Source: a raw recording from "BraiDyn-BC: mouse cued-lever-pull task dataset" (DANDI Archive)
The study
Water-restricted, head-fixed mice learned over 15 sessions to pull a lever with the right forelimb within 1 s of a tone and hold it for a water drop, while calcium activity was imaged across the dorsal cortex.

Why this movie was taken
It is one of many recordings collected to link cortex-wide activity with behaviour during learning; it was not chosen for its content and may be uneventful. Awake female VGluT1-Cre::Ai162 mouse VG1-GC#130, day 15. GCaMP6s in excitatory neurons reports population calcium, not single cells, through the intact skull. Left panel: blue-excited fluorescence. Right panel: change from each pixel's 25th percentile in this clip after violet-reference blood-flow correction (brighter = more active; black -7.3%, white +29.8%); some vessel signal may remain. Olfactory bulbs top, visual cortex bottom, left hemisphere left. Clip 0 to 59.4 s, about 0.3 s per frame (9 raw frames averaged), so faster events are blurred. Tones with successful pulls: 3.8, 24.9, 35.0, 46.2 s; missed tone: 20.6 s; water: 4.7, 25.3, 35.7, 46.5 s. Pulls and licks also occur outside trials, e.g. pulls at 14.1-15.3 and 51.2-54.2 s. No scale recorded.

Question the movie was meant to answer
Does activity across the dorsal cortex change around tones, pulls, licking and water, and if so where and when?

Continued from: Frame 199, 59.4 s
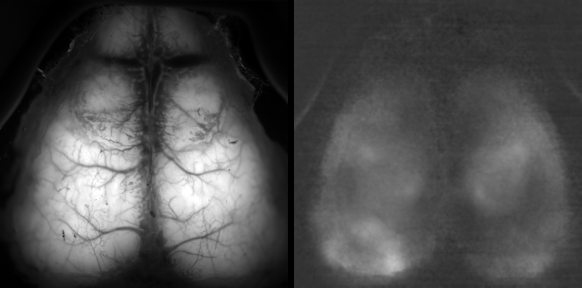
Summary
Excitatory neurons of the dorsal cortex switch between broad, mostly bilateral activation and quiet troughs, following what the mouse is doing more than the task events. GCaMP6s reports their summed calcium. Activation comes with every recorded lick bout, most with lever pulls: uncued (0.2-0.8, 14.0, 19.0, 23.8, 33.4, 51.2, 56.6, 58.7 s) and rewarded (from 4.8, 25.9, 35.5, 46.4 s). Frontal and motor signal is strongest at the start of a bout and usually fades while licking and pulling go on; somatosensory cortex stays active or fires again, for over 6 s after the third reward but only weakly after the fourth. Very brief frontal bursts occur at 18.9 s, with licks, and at 22.5 s, with no recorded lick or pull. The missed tone at 20.6 s falls in the trough between them, but successful tones also met a quiet cortex (3.9, 35.1 s). The movie ends with two uncued pull-and-lick cycles and left visual cortex raised.

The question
Yes for movement; not shown for tone or water alone. Frontal cortex rises around the onset of all 12 lick bouts, and after the second reward it waits for the first licks (25.9 s), not the water (25.3 s). Over 2 s bins, forelimb and hindlimb/trunk cortex follow whole-body movement closely (r about 0.8), frontal cortex less (about 0.6) and visual cortex hardly (about 0.2). This agrees with movement-related activity across the dorsal cortex in other tasks [PMC8324299]. A left forelimb lead fits the right-limb pull at 24.9-25.5 s and slightly at 46.5 s, but on average pulls raise both forelimb areas equally, the left focus also appears without a listed pull (24.3, 49.8 s), and a brief pull at 16.9 s recruits nothing. No distinct tone response is evident; the missed tone meets an ongoing state change. Pull, water and licking overlap, so many aligned trials are needed.

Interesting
1. Frontal and motor neurons burst on both sides at 18.9 and 22.5 s, gaining about 30% and 20% in one 0.3 s step. Their unprocessed fluorescence rises equally, so confidence that they are brief and mostly calcium is high. Similar brief steps of 20-30% appear in this mouse on day 2, around isolated single lick contacts, and smaller ones in another mouse of this genotype, so they are neither unique nor a product of late training. Abnormal synchronous discharges, known in some GCaMP6 lines but not tested in this one [PMC5604087], or lick-initiation bursts could explain them; the lick-free event favours the former, with low confidence. Full-rate imaging with electrocorticography and face video would separate these.

2. Paired posterior somatosensory/parietal areas repeatedly fall well below reference (3.3-4.5, 18.6, 23.1, 46.2 s), sometimes while midline cortex is raised. Almost all of these moments have low body movement, and the dips fill when movement restarts. In the first three the inferred violet signal is not lowered, so reduced firing in quiet is likelier than blood inflow; confidence is moderate. Electrode recordings there, with pupil and whisker tracking, would test it.

3. The olfactory bulbs tend to follow the dorsal cortex about 0.6 s later (r about 0.55), and similar lags of 0.3-1.2 s occur in four other recordings, but the link is loose: they stay high through the 45-46 s trough. Sniffing that changes with movement could drive this, since bulb output in awake mice carries sniff timing [PMC3610170]; a residual blood signal is the alternative. Confidence is high in the lag, low in the cause. A nasal respiration sensor would test this.

